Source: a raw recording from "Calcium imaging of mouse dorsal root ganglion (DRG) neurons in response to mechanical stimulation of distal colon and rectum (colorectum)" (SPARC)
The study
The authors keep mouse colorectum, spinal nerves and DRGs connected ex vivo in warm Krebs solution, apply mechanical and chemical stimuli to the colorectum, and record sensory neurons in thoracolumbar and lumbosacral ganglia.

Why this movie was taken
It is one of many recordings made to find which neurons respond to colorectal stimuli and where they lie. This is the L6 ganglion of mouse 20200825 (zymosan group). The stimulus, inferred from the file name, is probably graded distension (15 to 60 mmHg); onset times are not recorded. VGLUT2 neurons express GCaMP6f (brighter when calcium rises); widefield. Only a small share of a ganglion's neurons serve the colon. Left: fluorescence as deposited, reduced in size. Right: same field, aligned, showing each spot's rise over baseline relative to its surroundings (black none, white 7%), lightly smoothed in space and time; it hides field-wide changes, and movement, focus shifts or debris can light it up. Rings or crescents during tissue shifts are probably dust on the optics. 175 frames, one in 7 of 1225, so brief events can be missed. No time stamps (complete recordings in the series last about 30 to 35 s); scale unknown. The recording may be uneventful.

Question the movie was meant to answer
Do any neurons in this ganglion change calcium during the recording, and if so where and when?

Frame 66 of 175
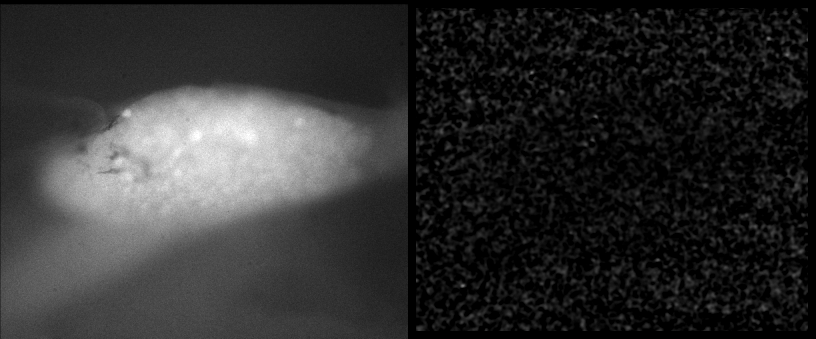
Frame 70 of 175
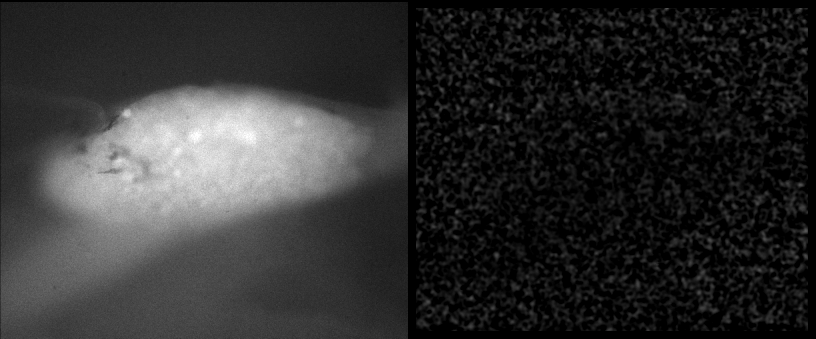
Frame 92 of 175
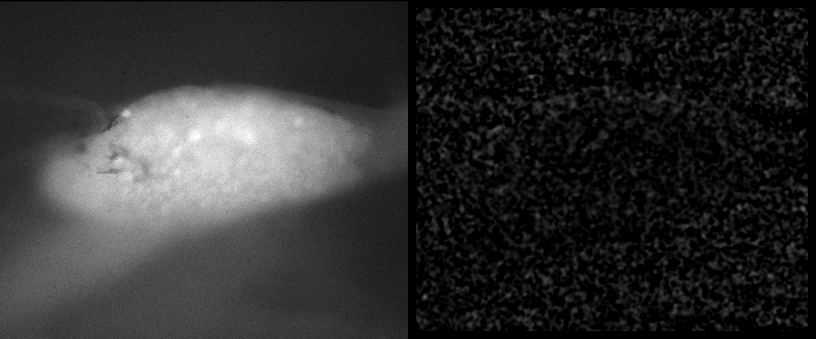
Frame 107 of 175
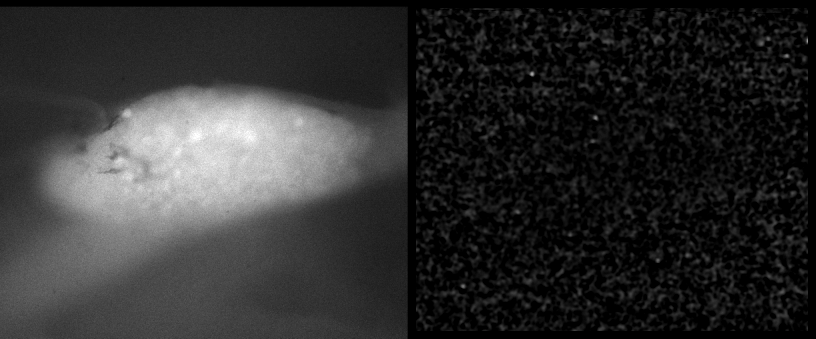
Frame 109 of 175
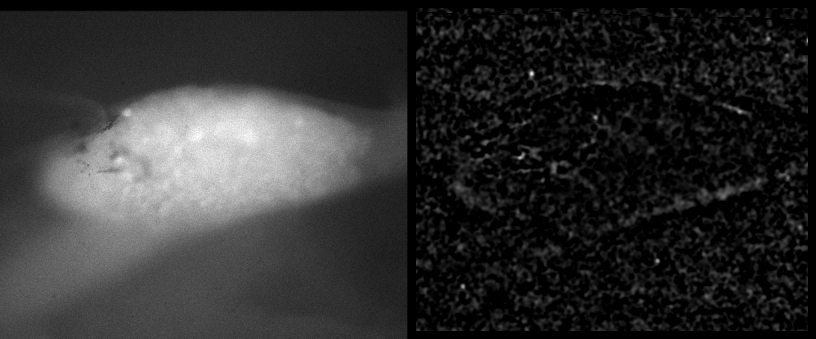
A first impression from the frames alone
The broad-end neuron fires in the empty slot of the displacement schedule, so its burst near frame 77 may not be spontaneous. Seen: held displacements start near frames 8, 41 and 107, spaced 33 and 66 frames apart, which is one and two steps of a 33-frame clock. A missing step would start near 74 and, with the usual hold of 24 to 25 frames, end near 98. The broad-end neuron starts to rise at about 73 and peaks at 77 to 78. The lower-margin neuron then fires at 83 to 88, inside that window, and at 97 to 102, at its expected end. A faint upper-margin line, present around 90 to 105, shows that the tissue is not exactly in its baseline position, although its timing does not match a clean step. From the earlier notes, a recording from another mouse shifts near 8, 40, 73 and 105. Inference: a pressure step may have been delivered with little transmitted pull, for example if the gut was slack, leaking or contracting. That would weaken the summary's case that these three bursts favour spontaneous activity. Against it, the same cell did not fire at the starts near 8 and 41, and its burst near 163 has no matching step.

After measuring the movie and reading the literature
The third gut-pressure step seems to be missing
A nerve cell in this mouse ganglion brightens about when the third of four programmed gut-stretch steps was due, but the tissue did not jump then, and in a second recording of the same ganglion the one cell that answered the first and second stretches did not rise in that slot, so the stretch probably never took effect and the burst is best read as ongoing activity.

The question was whether a neuron that brightens near frame 77 fires by itself or answers a gut-pressure step that left no visible pull. No pressure log exists here, so cause cannot be proved either way.

The burst is real. In unsmoothed fluorescence the broad-end cell reaches 3.2% at frame 78, exceeds all 241 control spots (z 6.1), and survives 8 of 8 spot sizes and motion regression. Its start is less certain: 74 with wide spots, but small spots are already raised at 70-73. The cell also bursts near 33 and 160. The lower-margin cell's large rise comes at 135-160; its rise at 84 is small and mostly disappears on motion regression, and the one at 98 is marginal.

The reader's clock is right. Camera dust gives tissue movement: 4 of 4 movies from other mice or days step four times, near 7-8, 40-41, 73 and 106, matching the published four 5-s pressures. The 2 movies of this mouse lack the third: 0.47 and 0.26 px, against 3.65, 6.12 and 10.92 px at the main movie's other starts.

Was pressure delivered without pull? One cell speaks against it. In the second recording of this ganglion, 1 of 83 somata answers steps one and two; it changes by 13, 11, -5 and 22% at the four starts. It answers step one although that field moved only about 1.2 px, and it answers step four fully. The source says low-threshold afferents answer all four pressures. The simplest inference is that the third step had no effect on this gut. The limits are plain: one cell, one movie, a separate run. No soma of 269 in the four other movies passes the same strict test, so the sensor rule has no independent positive case; looser candidates do rise at a real step three, but with motion mixed in.

That leaves the burst without a known stimulus. Two of three onsets lie within a frame of a scheduled edge, chance 0.051, after the fact; this weakens to 0.13 with two frames, and the match at 74 is lost if the onset is 70-72. Six of eight edges give nothing, and 160 has no edge. Ongoing activity is most likely, about 70%; flow without pressure about 10%; hidden pressure about 12%.

The use is practical: for these two files, silence in frames 74-98 should not be scored as failure to respond at 45 mmHg. Neither the record nor the parts I read of the nearest opened paper, PMC7991386, mentions it. Spontaneous DRG transients are already known (PMC11017743, abstract only).

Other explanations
1. Pressure reached the gut, pulled little on the ganglion, and evoked the burst (the reader's idea). For: onset at or just before 74. Against: the Lyr1 cell answers step 1, which moved that field only about 1.2 px, yet falls in slot 3. Limits: one cell, another run, adaptation not formally excluded (though it gives 22% at step 4). About 12%.
2. Valves switched without pressure, and flow or drainage excited a shear-sensitive afferent; the 33 burst would be drainage after step 1. For: 2 of 3 onsets near an edge; mucosal afferents ignore distension and answer flow. Against: 6 of 8 edges give nothing, 160 has no edge, onset may precede 74. Untestable without the log. About 10%.
3. Motion or focus artefact at 74-82. Against: no jump there, z 6.1 over 241 controls, survives motion regression and 8 of 8 spot sizes. About 3% for the broad-end cell; perhaps 30% for the lower-margin cell's rises at 84 and 98.
4. The step was left out on purpose for this mouse. Same consequence (no pressure); cannot be separated from a valve or column fault. Against: the next day's file with the same '2d' label has the step.
5. Off response of the lower-margin cell at 98: marginal, and 98 carries no tissue step in the main movie.

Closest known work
PMC7991386 (opened, read in part): nearest. Same rig, mouse line, protocol and tissue motion. What is left as new is only a file-level note: no visible third step in the 2 movies of this mouse, with a burst in that slot.
PMC6513768 (opened, read in part): same group, L6 ganglion, four 5-s steps, same cell classes, transients decaying in 1-2 s. No failed step or unevoked burst in the parts read.
PMC11017743 (not opened; abstract only): spontaneous calcium transients in mouse L4 DRG in inflammatory pain. Same kind of event; in vivo, other ganglion, no gut stimulus.
PMC12140901 (not opened; abstract only): vascular movement triggering clustered firing in injured DRG; no evidence for it here.

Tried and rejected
- Displacement: first registration script failed; whole-field dust correlation jumped between solutions; automatically picked points locked onto tissue edges and missed visible shifts. All discarded. Fixed dust only recovers the visible steps and agrees with the alignment border.
- Lyr1 and Lyr2 as one simultaneous recording: rejected, same dust at the same pixels but different motion; separate runs is an inference.
- Same broad-end cell in Lyr1: shift (14,7) px, r 0.70; mapped spot peaks at 1.4%, nearby signal lies by debris; not scored. Sensor cell in the main movie: not visible, responses 0.40, 0.25, -0.16, -0.43%.
- My earlier correction of the onset to exactly 74: withdrawn, depends on soma size.
- Strict search for further cells answering steps 1 and 2 in other movies: none, so no independent check of the sensor.
- Could processing have made it? The burst is in the unsmoothed left panel, so not made by the right panel's baseline, smoothing or contrast. The files are already aligned (black border), and one frame in 7 is kept: onset cannot be timed better than one kept frame, and a jump shorter than that could be missed, but not a 25-frame hold. The dust trace uses a 3-frame running mean, which blurs edges but cannot erase a held step.
- Literature searches 17, 22, 23, 24, 27 found no report of this.

